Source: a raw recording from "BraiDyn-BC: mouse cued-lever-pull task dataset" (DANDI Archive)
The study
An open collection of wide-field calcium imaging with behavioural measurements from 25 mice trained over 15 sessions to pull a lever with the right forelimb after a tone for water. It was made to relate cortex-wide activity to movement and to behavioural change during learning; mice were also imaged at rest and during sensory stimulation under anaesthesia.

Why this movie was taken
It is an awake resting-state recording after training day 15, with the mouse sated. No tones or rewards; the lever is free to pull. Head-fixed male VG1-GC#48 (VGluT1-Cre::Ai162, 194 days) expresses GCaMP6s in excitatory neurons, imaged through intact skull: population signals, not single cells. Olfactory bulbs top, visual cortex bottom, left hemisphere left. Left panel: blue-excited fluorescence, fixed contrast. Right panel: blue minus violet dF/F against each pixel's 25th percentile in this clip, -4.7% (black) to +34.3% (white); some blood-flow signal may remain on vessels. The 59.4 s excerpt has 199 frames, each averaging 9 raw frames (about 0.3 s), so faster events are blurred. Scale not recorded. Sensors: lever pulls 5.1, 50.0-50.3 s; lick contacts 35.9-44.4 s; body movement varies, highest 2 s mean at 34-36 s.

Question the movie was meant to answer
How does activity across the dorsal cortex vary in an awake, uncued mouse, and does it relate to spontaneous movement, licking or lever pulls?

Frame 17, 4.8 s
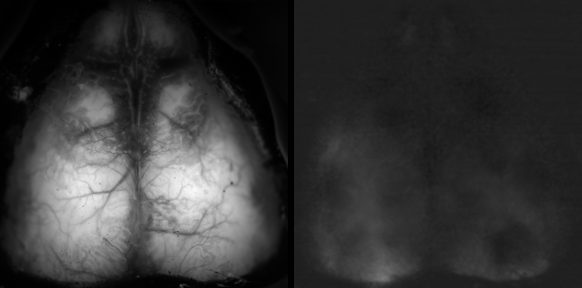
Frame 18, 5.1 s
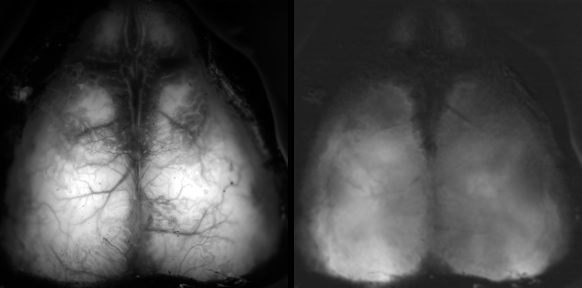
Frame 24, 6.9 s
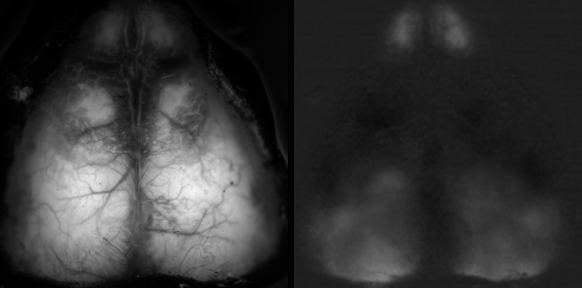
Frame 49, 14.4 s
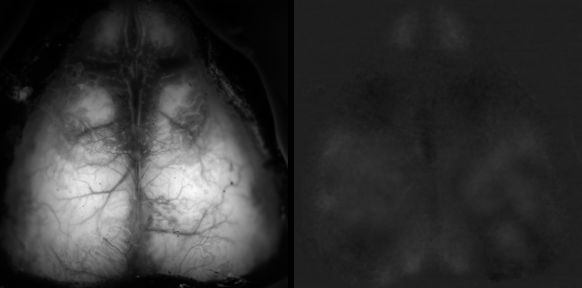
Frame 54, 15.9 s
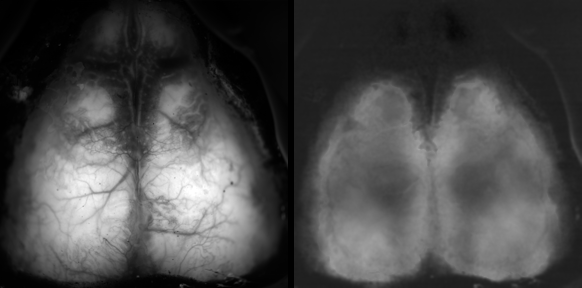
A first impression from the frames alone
Olfactory bulbs tend to be low when retrosplenial cortex stands out, and high when it is relatively quiet. Seen: retrosplenial cortex is raised beside the midline at 1.5, 3.3, 9.9, 11.7, 15.9, 25.2 and 49.2 s, and one or both bulbs are then at or below baseline. The bulbs are high at 18.0, 27.0, 34.5, 39.0 and 55.8 s, when retrosplenial cortex is among the lowest cortical areas. The notes treat bulb timing mainly as a lag behind the whole cortex and do not report this opposition. Established: bulb output neurons follow sniffing. Inference: a still state with slow breathing may favour retrosplenial firing, while active sniffing and movement favour the bulbs and body map. The bulb lag after broad events could partly be a switch between these states.

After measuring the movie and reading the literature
Smell bulbs mostly do not oppose retrosplenial cortex
In six one-minute movies the smell bulbs and the midline retrosplenial cortex never moved in opposite directions overall; in the main movie they rise together with the bulbs about a second late, and they look opposed mainly because retrosplenial cortex stands out when the touch areas that rise with the bulbs are quiet or not yet active.

Not tested first: breathing was not recorded and only 0.3 s averages were available, so no claim about sniffing or mechanism is tested here. One of six movies, from another mouse, goes against my reading.

A reader saw that when retrosplenial cortex (RSC), the strip beside the midline, stood out, the olfactory bulbs were dark, and that the bulbs were bright when RSC was relatively quiet. They inferred a switch between a still state and an active, sniffing one.

The frames are mostly as described. The bulbs are low in 7 of 7 'RSC' frames, though RSC is not raised in one of them. In 3 of 5 'bulb' frames RSC is itself at its 75th to 96th percentile.

Over the clip the two rise together: r=+0.39, or +0.63 with the bulbs about 0.8 s late. The raw correlation is positive in six of six movies, near zero in two. Removing global cortex at zero lag gives a significant negative in four of six, including this one (-0.31). Allowing the bulbs to follow cortex over 1.5 s leaves it in one of six, and in this movie gives +0.06.

The bulbs are better predicted by the touch-related body map. After its recent signal is removed, RSC has no significant relation to the bulbs in six of six. Injected effects of -0.3 would usually have been detected; effects of -0.2 often would not. RSC prominence is nearly inverted body-map signal (r=-0.92). Other controls disagree: with body-map signal at zero lag a negative stays in four of six, a two-lag control leaves one in other3, and other region controls leave one in other4 and other6. In other6 it survives lagged global and body-map signals together (-0.35).

The state idea is partly right. RSC prominence falls with movement in six of six, and the bulbs rise with movement clearly in five of six. But RSC itself also rises with movement in six of six, so stillness makes RSC stand out relatively rather than raising it.

The raw data were averaged in time and shown against each pixel's own baseline. Averaging blurs breaths and short lags, excerpting leaves one minute per mouse, and viewing frames against brighter neighbours can create the impression of opposition. Blood-flow residue cannot be fully excluded.

The dataset paper, the nearest I opened, reports bulb and retrosplenial traces sharing a pupil-like time course in a task session, consistent with the positive sign. I found no published opposition, and conclude that this movie shows relative brightness and lag rather than a demonstrated opposition.

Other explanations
State switch (stillness favours RSC, activity favours bulbs and body map): about 17%. For: RSC prominence over somatosensory falls with load-sensor movement in 6 of 6 (r -0.47 to -0.83), and OB rises with it (r 0.68-0.87 in 5 of 6; other4 0.11). 2 s partials after global and load are negative in 5 of 6 (-0.03 to -0.65; other5 +0.28). Against: RSC itself rises with movement in 6 of 6 (0.38-0.83); RSC after global has no consistent relation to load (-0.16 to +0.42), and after somatosensory it is near zero (-0.05 to +0.25). So stillness goes with relatively, not absolutely, prominent RSC.
Specific OB-RSC competition: about 4%. Against: after global cortex, frontal cortex is more negative than RSC in 4 of 6. For: RSC is the more negative in main (-0.31 vs -0.27) and other6 (-0.63 vs -0.27).
Residual blood-flow or breathing-related oxygenation: about 4% as main cause. RSC tissue rather than vessels carries the effect in the maps; the uncorrected panel is similar, which does not exclude it. The violet channel was not available to test this.
File artefact or noise: not the main cause.

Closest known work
Nearest: PMC12307678 (passages opened): same dataset; OB and RSPagl share a pupil-like time course in a task session. Same sign as raw data here; no opposition, rest analysis or lag in passages read. What is left as new is only that OB lags cortex and that the apparent opposition is explained by the body map, in six short clips.
PMC11116703 (passages opened): retrosplenial components dominate in deep anaesthesia and diminish towards wakefulness, where sensory-motor areas are prominent. Similar contrast by state; anaesthesia, and no bulbs in passages read.
PMC6893036 (passages opened): locomotion raises breathing rate and oxygenation, including in the olfactory bulb; oxygen, not calcium.
PMC7378796 (passages opened): OB activity is sniff-locked and state-modulated; no cortex.
PMC13313688 (passages opened): RSC first dorsal area to discriminate context after whisker stimulation; task-evoked.
PMC11136495 (passages opened): a neuron group denser in retrosplenial, visual, barrel and auditory areas is active in whisking; no bulb signal.
PMC4887653 (abstract only): sniffing and whisking coordinated by brainstem circuits.
None of the ten searches that ran showed a report of OB-RSC opposition.

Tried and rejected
Raw opposition: rejected, positive sign in 6 of 6. Zero-lag partial as proof: rejected, significant in 4 of 6 but in only 1 of 6 after lagged global cortex. Prominence as an independent measure: rejected, mostly inverted somatosensory signal (r -0.77 to -0.92 in 6 of 6). My first statement that nothing is left in any movie was too broad: other6 survives the combined control. Anterior and narrower RSC regions kept the sign in 5 of 6; anterior other3 turned slightly positive (+0.10, not significant). Event averages on RSC-residual peaks select for RSC and are illustrative only. Not run for lack of data: full-rate signals, respiration, pupil, violet channel. The many tests were not corrected for multiplicity.

